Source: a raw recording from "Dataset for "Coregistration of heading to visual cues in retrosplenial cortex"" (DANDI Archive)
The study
The authors image calcium activity in posterior dysgranular retrosplenial cortex of awake, head-fixed mice in a round, air-floated chamber with visual cues on its wall. They ask how this cortex relates the sense of heading to visual landmarks, recording local excitatory neurons or axons from the anterodorsal thalamus or higher visual areas.

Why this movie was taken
It is one of many recordings, not chosen for what it shows, and may be uneventful. Male wild-type mouse SKKS098; AAV-Syn-GCaMP6s injected in AM/PM labels their axons in retrosplenial cortex (stray cell bodies or dendrites possible). Brightening reports calcium rises. A motor turns wall and floor; the stars-and-bars pattern repeats every 180 degrees. First rotation block, lit according to protocol. Full turns end at 19.0, 37.5 and 56.0 s. Left: fluorescence. Right: dF/F against each pixel's 25th percentile in this clip, smoothed, black -22.0% to white +140.3%. Two-photon excerpt, raw frames 237-836 of 7550, 4 averaged per frame (0.4 s), 0-59.6 s assuming 10 frames/s (file states about 20). Pixels 1.82 µm. Sideways motion corrected; focus shifts remain and can change the whole field. Cue positions unrecorded; picture may be rotated or mirrored.

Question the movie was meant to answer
Does activity of these axons vary with heading relative to the chamber, and if so where and when?

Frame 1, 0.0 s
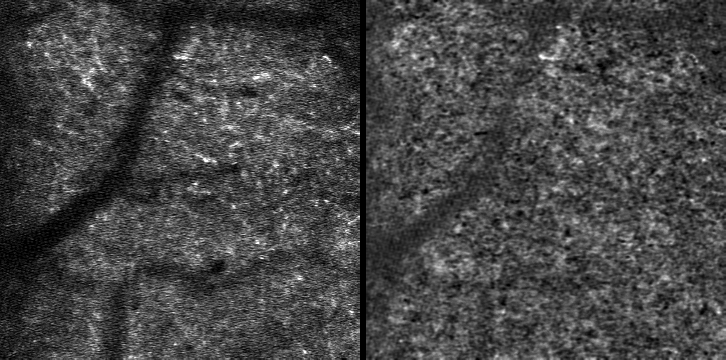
This patch of retrosplenial cortex is threaded by axons from the higher visual areas AM and PM, which probably bring visual landmark information to a region that relates it to heading. Their GCaMP6s-filled arbors form a fine, grainy felt, with bright puncta and short segments that are probably boutons and axon stretches. Blood vessels carry no indicator and absorb light, so they cut dark branches through it. When spikes reach a bouton, voltage-gated calcium channels open, calcium drives transmitter release, and GCaMP6s brightens, then fades over roughly a second or more, smearing fast firing.

The chamber turns around the fixed head, sweeping the cues across the mouse's view. Because the pattern repeats every 180 degrees, axons driven by what is seen could respond twice per turn, about 9 s apart, whereas axons that distinguish opposite headings should favour one of them.

At this moment the population looks mostly quiet, with dF/F near baseline and no coordinated activation. A short segment beside the upper part of the large vessel is clearly raised, probably an active axon, and weaker patches lie on the far side of that vessel and farther down beside it. One frame cannot separate these from noise or a focus shift, nor show any tuning.

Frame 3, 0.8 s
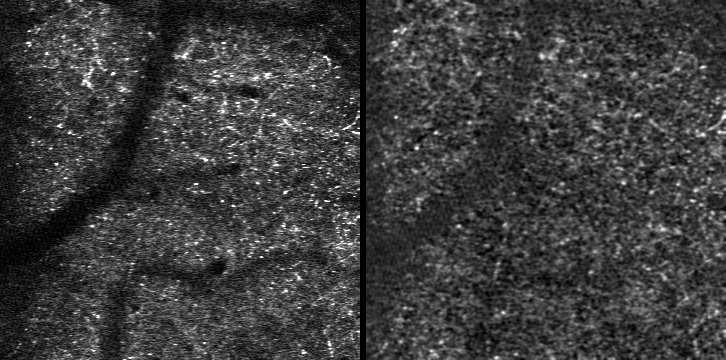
The tissue most likely moved at the start and is now back in the focal plane, so little of this change can be read as axon firing. Boutons across the field turn from a blurred felt into crisp points within 0.4 s, and small dark profiles near the large vessel sharpen, which calcium cannot explain. A startle or postural adjustment could move the brain this way, but the mouse's behaviour is not visible.

The best candidate for activity is a curved axon stretch at the edge of the field farthest from the large vessel, which stands above baseline at 0.4 s and stays up at 0.8 s. It was already faintly visible, so it may simply have come into focus. A small bouton cluster below it peaks at 0.4 s and has largely dimmed by 0.8 s, fast for GCaMP6s decay and more like passing through focus.

The segment beside the vessel remains raised but weaker. The patch lower along the vessel has mostly gone, so it was probably out-of-focus signal or noise. No heading-related pattern is evident yet.

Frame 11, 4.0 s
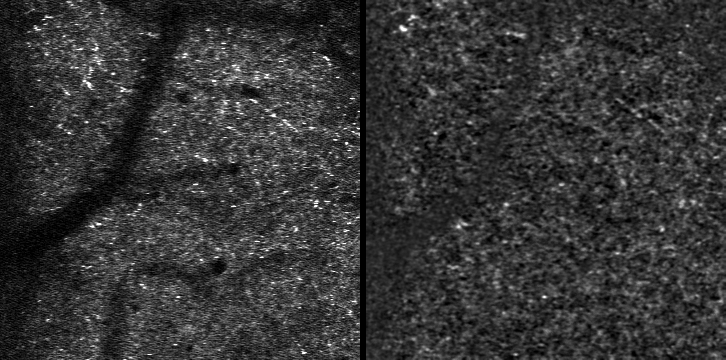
A small group of boutons probably became active here, the clearest candidate so far. In the far upper corner of the tissue patch on the other side of the large vessel, a tight cluster rises within 0.8 s to about twice its baseline by 2.8 s and is still raised at 4.0 s. An abrupt onset with a plateau over a second long suits repeated spiking in one axon or a few neighbouring ones, with GCaMP6s blending the spikes. Most surrounding neuropil stays near baseline, so a field-wide change cannot explain it, though a local depth change could. A single bouton toward the opposite edge also stands out from 2.4 to 3.6 s, then dims.

The curved axon stretch fades to a weak trace between 0.8 and 2.4 s, a time course that suits calcium clearance, although settling tissue could contribute.

If the cluster follows the visual pattern, it should brighten again near 12 s; if it prefers one heading, near 21 s.

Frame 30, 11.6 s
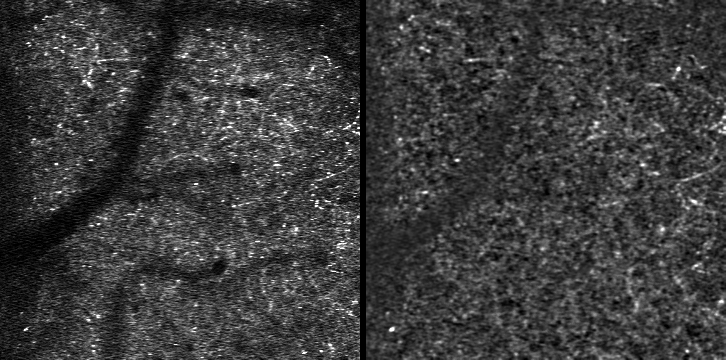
Different axon stretches and bouton groups brighten in succession rather than the whole population together, as would happen if each input responded to a different part of the passing pattern. A compact cluster beside the small dark vessel profile jumps up at 4.8–5.2 s, halves by 7.2 s and lingers to about 9 s, a plausible calcium transient. A lone bouton nearer the far edge is up at 6.4 s and stays up. At 8.0–9.2 s a branched, oblique process below the small profile stands out together with a short axon beside the upper vessel, and a thin axon brightens at the far edge.

The curved stretch and boutons at the far edge, last raised near 0.8 s, are up again at 10.4–11.6 s. That is about half a turn later, with no field-wide blur, and is the first hint of a response that follows the repeated wall pattern. The large vessel's side branch fades slightly near 8.8 s, so focus may add to some of these changes.

The upper-corner cluster holds, with dips, to about 9 s. A partial signal at 11.6 s is too weak for a clear half-turn repeat.

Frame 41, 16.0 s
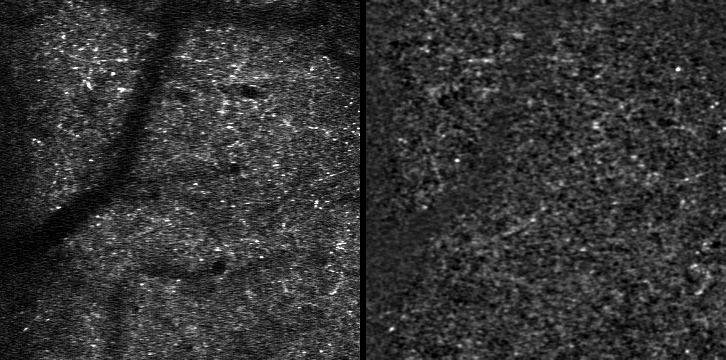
One axon on the far side of the large vessel is probably firing here. By 12.4 s a thin, gently curved stretch rises along its length, from near the upper-corner cluster toward the short segment beside the vessel. It stays up through 14.4 s and largely fades by 15.2 s, while the short segment remains weakly raised. Two seconds or so of signal along one process suits a spike burst reaching its successive boutons. A patch nearer the vessel joins at 13.2 s, but drifting focus could contribute.

The timing is near the half-turn repeat predicted for the corner cluster, but this is mainly a different structure, and the cluster itself gives only brief partial signals. If this axon follows the pattern, it should return near 21.7 s; if it prefers one heading, near 30.9 s. The compact cluster of 5.2 s is weakly raised again at 13.2–14.4 s, about half a turn on, at roughly half its first strength.

The thin axon at the opposite edge sinks by 13.2 s and partly returns from 14.4 s, when the vessel's side branch looks paler, so focus may contribute. Several lone boutons stay raised throughout, showing no heading dependence here.

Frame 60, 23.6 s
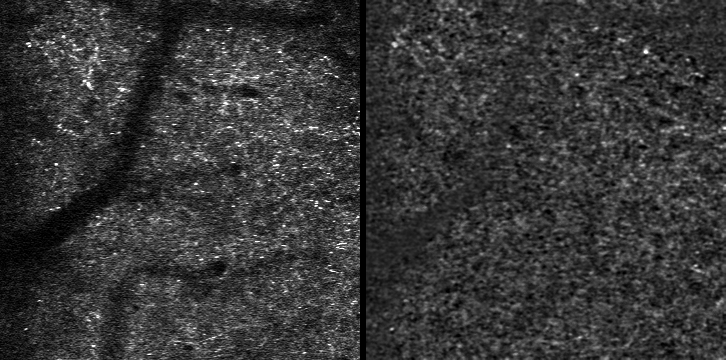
Retrosplenial inputs repeat an earlier response here, half a turn on. At 16.8–18.4 s the branched, oblique process near the small dark vessel profile brightens again and fades, about 9 s after its appearance at 8.0–9.2 s, and the short axon beside the upper vessel returns with it. The chamber now faces nearly the opposite way, so axons driven by the repeated wall pattern explain this better than a single preferred heading. The far-edge boutons follow suit: raised at 0.8 and 10.4 s, they are up again at 20.4–21.2 s.

Another axon probably fires early in the second turn. Its boutons along the upper edge stand out as a beaded line at 22.4 s, and all but one largely fade by 23.6 s.

At 19.6–20.0 s the neuropil blurs, indicating brain movement, which may help expose structures that follow, including a thin axon low in the field from 20.8 s.

A bouton pair brightens at 21.2 s about 30 µm from the upper-corner cluster. The cluster itself stays at baseline, so its one-turn prediction fails. The curved axon of 12.4 s does not clearly return near 21.7 s.

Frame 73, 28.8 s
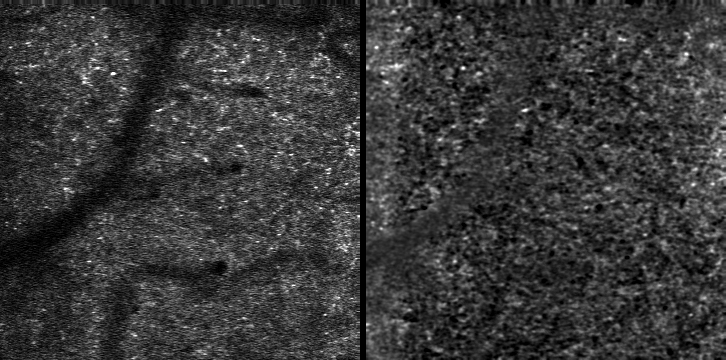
Several retrosplenial inputs fire together here, the most convincing activity so far. At 24.0 s at least seven separate boutons, some across the large vessel, rise together above a quiet neuropil. They nearly double in brightness by 25.2–25.6 s and decline to a little over half that rise by 28.0 s, a time course that suits a spike burst reported by GCaMP6s. They may belong to one branching axon or to axons sharing a drive. Their sharp, simultaneous onset without any field-wide blur makes focus an unlikely cause.

The branched, oblique process brightens at 26.4 s for the third time, after 8.0–9.2 and 16.8–17.6 s. Three appearances spaced by half a turn, at nearly opposite headings, suggest that its axon follows the repeated wall pattern.

The bouton pair first seen at 21.2 s, near but distinct from the original upper-corner cluster, is up again at 26.8–28.0 s.

By 28.8 s brain movement disrupts the whole field, so the boutons' disappearance cannot be read as calcium clearance. If the string follows the pattern, it should return near 33–34 s; if it prefers one heading, near 43 s.

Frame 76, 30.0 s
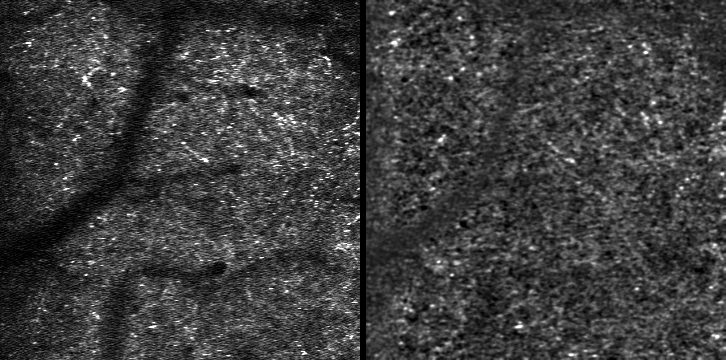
The brain most likely settles back toward its earlier depth here, so the retrosplenial inputs reappear because they return to focus rather than because they all start firing. From 28.8 to 29.6 s the neuropil stays washed out and patchy, with few boutons resolved. By 30.0 s crisp boutons return across the whole field within 0.4 s, including sites on both sides of the large vessel. A bout of body movement could displace the tissue for about a second in this way, but the mouse's behaviour is not visible.

A few structures stand above their baseline at 30.0 s: an oblique axon stretch with a bright end near the small dark vessel profile, a bouton group between it and the far edge, and a bouton pair across the large vessel. They may carry calcium from spikes during the movement, but their onset was hidden. The far-edge boutons seen near 0.8, 10.4 and 20.8 s are also raised, about half a turn after their last peak, although the movement makes this repeat less secure.

The curved axon of 12.4 s is not clearly back, though its one-turn test, near 30.9 s, is still to come.

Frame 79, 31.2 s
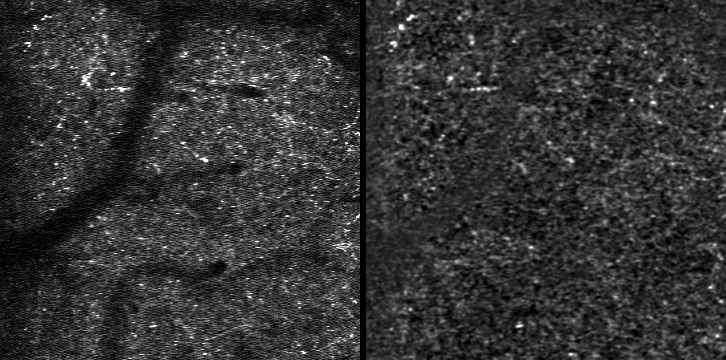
One short axon segment beside the upper large vessel probably fires here. It lights up as a row of closely spaced boutons at 30.8 s and stays up at 31.2 s while the surrounding neuropil stays dim, which suits spikes filling successive boutons with calcium. The original upper-corner cluster climbs beside it, reaching more than double its baseline by 31.2 s, while the neighbouring bouton pair of 21.2 and 27.2 s is also raised.

The segment lies at one end of the axon seen at 12.4 s and was itself raised then, so it meets the one-turn prediction of 30.9 s. The curved stretch is not clearly back, however, so the repeat is partial. The corner cluster's return comes about three half-turns after 2.4 s, but it gave only a brief, weaker signal near 12 s and none near 21 s. It therefore does not reliably follow the wall pattern or a single heading.

Elsewhere, the oblique axon fades to its bright end and the bouton pair across the vessel weakens by 31.2 s. Calcium clearance could explain this, although thin processes emerging near the far edge leave room for a change of focus.

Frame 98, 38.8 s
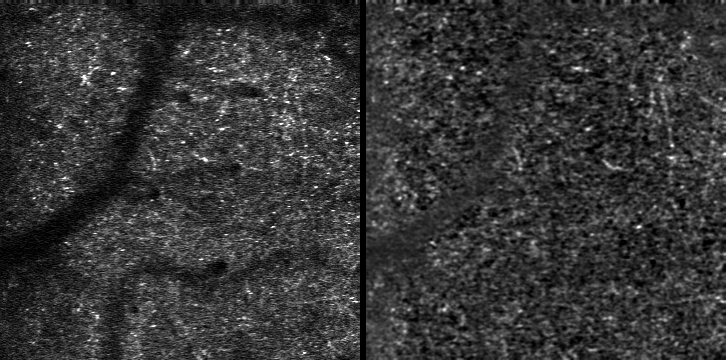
The coordinated string of boutons returns, about half a turn after its first burst. Its members on both sides of the large vessel rise again from 31–32 s, peak at 33.6–34.4 s with over half their first amplitude, and fade by 38 s. Because the chamber faces the opposite way, this supports drive from the repeated wall pattern.

The short axon beside the upper vessel winds down, dropping to about half its peak by 34.0 s. The original upper-corner cluster clears over the same period. The neighbouring bouton pair instead flares again at 35.6–37.6 s and is lost by 38.8 s.

Other inputs join at 33.6 s. Bouton rows brighten across the large vessel and fade within about 2–3 s, while beaded columns beside the vertical lower vessel stay raised to 38.4 s, so these axons differ in how long they fire. A thin axon at the far edge appears by 38.0–38.4 s.

At 38.8 s the field blurs again as the brain moves. Such movements near 20.0, 28.8 and 38.8 s are roughly half a turn apart, so posture may itself follow the rotation and could mimic tuning in structures that appear only then.

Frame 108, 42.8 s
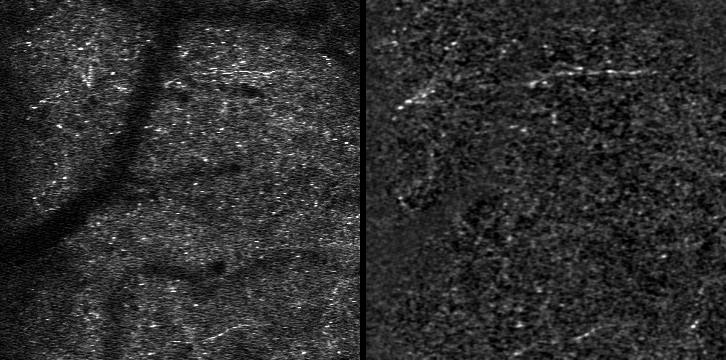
Two axons in the upper part of the field probably start firing late in this interval. At 42.0 s a row of evenly spaced boutons across the large vessel lights up within 0.4 s while its neighbours stay resolved, which suits spikes filling successive boutons with calcium. By 42.4 s a long axon on the vessel's opposite side, barely visible at 42.0 s, stands out along its length. The tissue is steady as both rise, so firing explains them better than movement.

Low in the field, a thin axon emerges by 40.8 s and is strongest at 42.4 s. It matches the one raised at 20.8–22.4 s and more weakly near 32 s, so it has now come up three times about half a turn apart, as an axon following the repeated pattern would. The thin far-edge processes fade by 41.6 s, after the movement at 38.8–39.2 s has passed.

The bouton string of 24.0 and 34 s begins a weak rise by 42.8 s, on its half-turn schedule. The row across the vessel lies apart from the rows of 33.6 s, so it represents different boutons.

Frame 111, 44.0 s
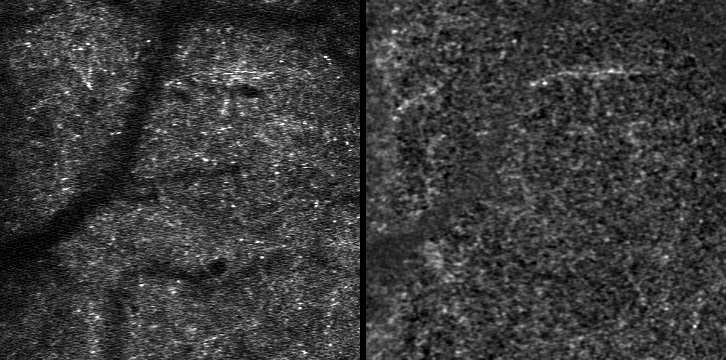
The long axon in the upper field probably keeps its calcium raised after a burst. It stands out at 42.8 s, is still traceable at 43.6 and 44.0 s, and weakens only partly, even though the brain is moving. This persistence supports firing more than a brief pass through focus, though it cannot tell slow GCaMP6s decay from continued spiking. The bouton row across the large vessel dims from 43.2 s but keeps a weak trace, which suits calcium clearance with some loss of focus. The string of 24.0 and 34 s is also raised, though weakly, near its next half-turn time.

Other changes look mostly mechanical. By 43.6–44.0 s many boutons blur, the thin axon low in the field fades, and the large vessel itself looks paler. The diffuse patch appearing beside the lower large vessel at 44.0 s has no bouton or axon shape, so it is probably tissue displaced at the vessel edge. The neuropil brightens broadly as this happens.

No earlier note records this long axon one turn before, near 24 s. If it follows the half-turn pattern, it should return near 52 s; its next full-turn test falls beyond the clip.

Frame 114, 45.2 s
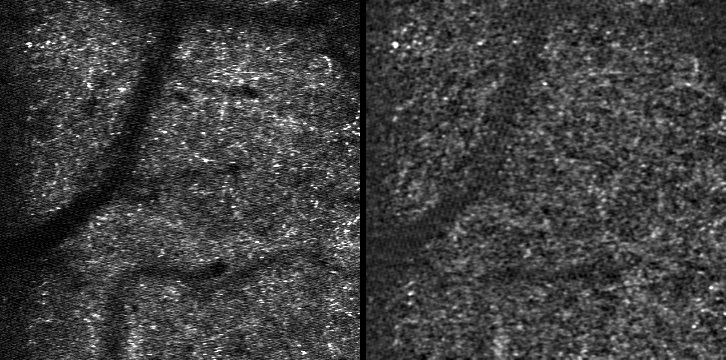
The long upper axon probably clears calcium after its burst. Its beaded length stays up at 44.4 s, breaks into fragments by 44.8 s and is barely traceable at 45.2 s. This gradual fall, about 2 s after its rise, suits GCaMP6s decay, though movement may hasten it. A bright bouton near its vessel-side end stays raised but weakens. The diffuse patch beside the lower vessel is gone by 44.8 s, supporting tissue displacement.

The neuropil is now about a quarter brighter than at 43.2 s, the largest field-wide rise of the clip. It follows the movement, so it may combine refocusing with a broad burst of input activity.

Near the upper corner, the bouton pair of 21.2, 27.2 and 36.8 s brightens sharply at 45.2 s. The last three times are roughly half a turn apart, but this pair was also raised at 30.0–34.4 s, so its selectivity is poor. The original corner cluster stays quiet.

The far-edge boutons emerge at 45.2 s, near the half-turn schedule of their earlier peaks, while a hooked process near the far upper edge appears from 44.8 s. Refocusing after the movement may help reveal both.

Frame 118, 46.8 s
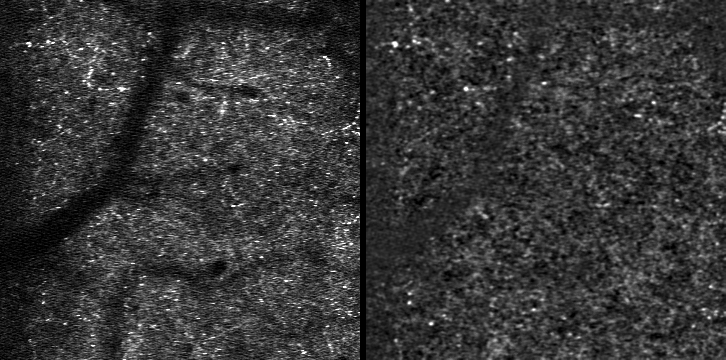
The bouton pair near the upper corner probably keeps firing, or holds calcium from a recent burst. The brighter one stays strongly raised from 45.2 to 46.8 s, and a short row of neighbours is up beside it by 46.4–46.8 s. Because this signal outlasts the earlier brain movement, firing explains it better than a brief pass through focus, although GCaMP6s cannot separate continued spiking from slow decay. The row also rose near 28 and 36.8 s, so its timing again suits the half-turn pattern.

A short row of boutons between this group and the large vessel also emerges at 46.0 s and persists, with one bouton strongest at 46.8 s. It may be another active axon, but drifting focus could have exposed it.

The hooked process loses its dF/F signal gradually by 46.8 s as the lower vessel's branch fades, so it is probably leaving focus, as its appearance suggested. Several far-edge boutons remain raised.

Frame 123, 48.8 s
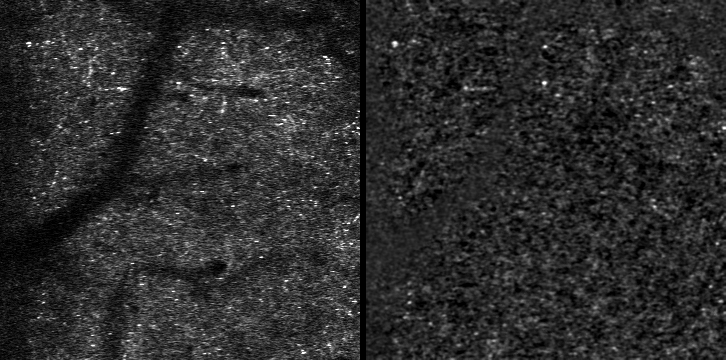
The upper-corner inputs probably wind down their burst. The brightest bouton and its neighbours stay raised to 48.0 s; by 48.4 s the neighbours have nearly dropped to baseline, while the brightest bouton remains up but weaker at 48.8 s. It has been raised for about 3.6 s, longer than one brief burst would usually leave in GCaMP6s, so spiking was probably sustained. If the chamber turns steadily, that spans about 70 degrees, though slow decay widens any response.

The short row between this cluster and the large vessel fades to a trace, as expected for calcium clearance. Across the vessel, one bouton stays up and another above it joins by 48.4 s. A small bouton pair toward the far edge emerges at 48.0 s and persists, while a short segment above it flickers and then fades.

The neuropil also dims broadly by 48.8 s. This could be a small depth change or less diffuse input activity, and it may hasten the apparent decay.

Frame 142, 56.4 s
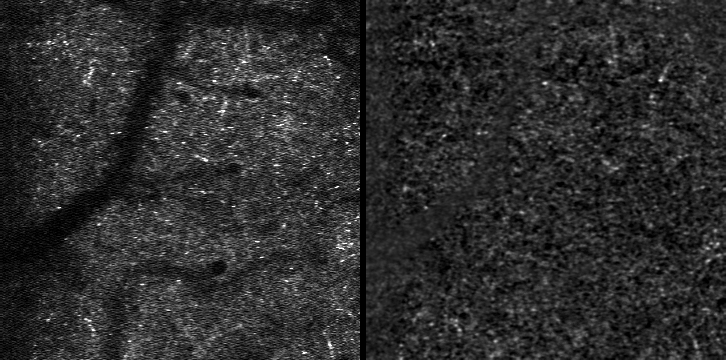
Several identifiable inputs return in their half-turn sequence here, strengthening the case for visual drive. At 51.2–52.8 s the long upper axon of 42.8 s lights up again in the same place, weaker but close to its prediction near 52 s. Members of the bouton string of 24.0, 34 and 44 s rise across the vessel over the same period, most clearly at 52–54 s, and the thin axon low in the field is raised again at 50.4–52.8 s. Then, at 53.6–55.2 s, the branched, oblique process near the small dark vessel profile stands out strongly, as it did at 8.0–9.2, 16.8 and 26.4 s.

Each step brings back boutons and axons last seen at the opposite heading, in the same order, with no field-wide blur. This is what axons reading the repeated stars and bars should do. Drifting focus remains a partial influence, since several repeats are weaker than before.

Near the upper corner, the bouton pair dims at 50.0 s and weakly returns at 51.2 s. The row beside it rises at 54.4–55.2 s, about half a turn after 46.8 s.

A beaded stretch beside the lower vessel and a far-edge group emerge by 54.0 s, then weaken by 56.4 s.

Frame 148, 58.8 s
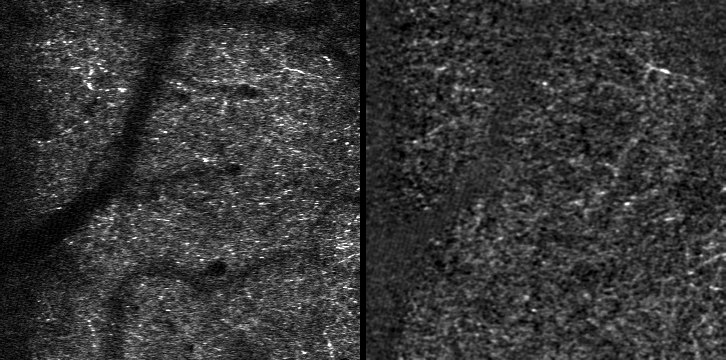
One axon at the edge farthest from the large vessel carries raised calcium for about 2 s. It stands out along its length by 56.8 s, wavers at 57.6 s and stays raised to 58.8 s. The same thin stretch appeared at 38.0–38.4 s, about one turn earlier and just before the brain moved, but it was quiet near 47.5 s, half a turn between. It is therefore a candidate for preferring one heading, though it was also quiet near 19 s and two matching passes are too few.

A short stretch near the far upper edge fades by 57.6–58.0 s, as calcium clearance or defocus would produce. Close by, a branched process becomes strong at 58.8 s for the first time, about 60 µm from the hooked one of 44.8 s and probably a different structure. Boutons sharpen across the large vessel and the neuropil brightens broadly at the same moment, so focus or a shared burst of input could contribute. The lone bouton beside the upper vessel stays raised, showing no heading dependence.

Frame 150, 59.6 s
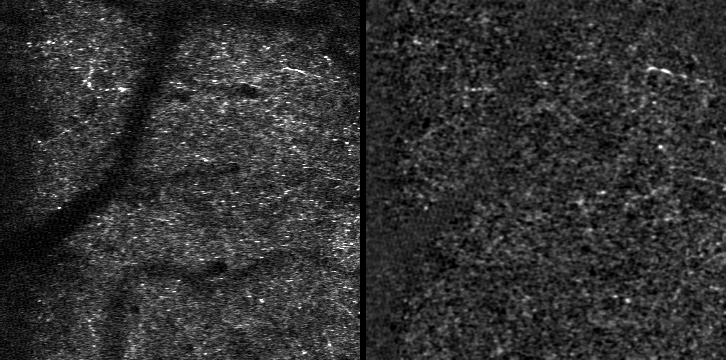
The branched process near the far upper edge probably still carries calcium from a burst: it stays strongly raised to 59.6 s, and a beaded continuation toward the edge remains visible even as the surrounding neuropil dims. That persistence favours firing. It had not clearly lit up before, so nothing can be said about its heading dependence.

On the far side of the large vessel, the short row of boutons beside the upper vessel is clear at 59.2 s and holds at 59.6 s. It is the segment that fired at 12.8–14.4 and 30.8–32.4 s. The new response comes about three half-turns after the last, but the segment was also up at 45.6–48.8 s, off that schedule. The axon at the far edge weakens while another thin process emerges above it. The lone bouton beside the upper vessel is weaker but still raised.

The clip ends with two kinds of input. Some boutons and axons have returned about every half turn, as inputs following the repeated wall pattern should, while others fired once or irregularly. Gradual focus drift changes which axons can be seen, but it does not explain an ordered sequence that recurs at opposite headings.

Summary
Axons from visual areas AM and PM bring visual information to retrosplenial cortex; both areas supply it in mice [PMC13181125]. Spikes open calcium channels at their boutons, driving transmitter release, and GCaMP6s reports the calcium rise for a second or more. Across about three turns, different boutons and axons brightened in an ordered sequence that recurred about every half turn. A branched process peaked near 8.4, 16.8, 26.4 and 54.4 s, weakly near 35 and 45 s. A string of at least seven boutons fired from 24.0 s, then more weakly near 34, 44 and 52.8 s. Far-edge boutons rose near 0.8, 10.4, 20.8, 30 and 45.6 s. Other inputs did not fit: one upper-corner cluster fired at 2.4–9 s and 31–34 s, a neighbouring bouton pair at many times, and a bright process only at 58.8–59.6 s. Brain movements blurred the field near 0, 20.0, 28.8–29.6, 38.8–39.2 and 44 s, and slow drift between about 16 and 30 s changed which axons were in view.

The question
Yes: activity varies with heading, mainly with a 180-degree repeat, as expected for axons following the repeated wall pattern. The fine bouton pattern resembled itself at separations of 180, 360, 540 and 720 degrees, and was dissimilar midway between them. Compared with other passes, each moment's pattern gave the chamber's position within the half-turn with a median error of about 8 degrees (chance 45). Preferred positions agreed between the two halves of the clip. Tuned sites lay across the field on both sides of the large vessel, and preferences covered the whole half-turn, with most near 15–45 degrees and the opposite headings; calcium delay shifts these values. Opposite headings were not distinguished by the population, and no axon convincingly preferred one heading. The same repeat appears in another recording from this site and in two from another mouse. In two recordings not described as having a repeated wall pattern, opposite headings did not match. Focus is an incomplete explanation, because the sequence did not run backward, as it would if one plane moved up and down, and neighbouring axons peaked at different headings. Eye position, posture and three-dimensional brain movement locked to the view remain possible contributors.

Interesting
1. The inputs treat opposite headings alike, so retrosplenial cortex would need another signal, perhaps from the head-direction system, to tell them apart. In rats, some dysgranular retrosplenial cells in a rotationally symmetric space also have paired, opposite directions [PMC6055052]. I am confident of the half-turn repeat, less so that vision alone drives it. Test with one wall cue, in darkness, and with a calcium-insensitive label.

2. Seven separated boutons, some across the large vessel, rose together at 24.0 s and recurred on later half turns. They could belong to one branching axon, or to several sharing a view or arousal signal. I am confident they fired together. Test pairwise correlations over the full recording, with sparse labelling to trace branches and pupil tracking to assess arousal.

3. The neuropil brightened by roughly 5–10% about every 3 s until about 34 s, often after the vessel region brightened, which suggests small brain movements. It could mix movement with a shared calcium rise, perhaps as the mouse adjusts its eyes or posture to the turning wall. Another recording from this site lacks this rhythm, so the apparatus is an unlikely sole cause. Confidence is moderate for the rhythm and low for its origin. Film the eyes and body.

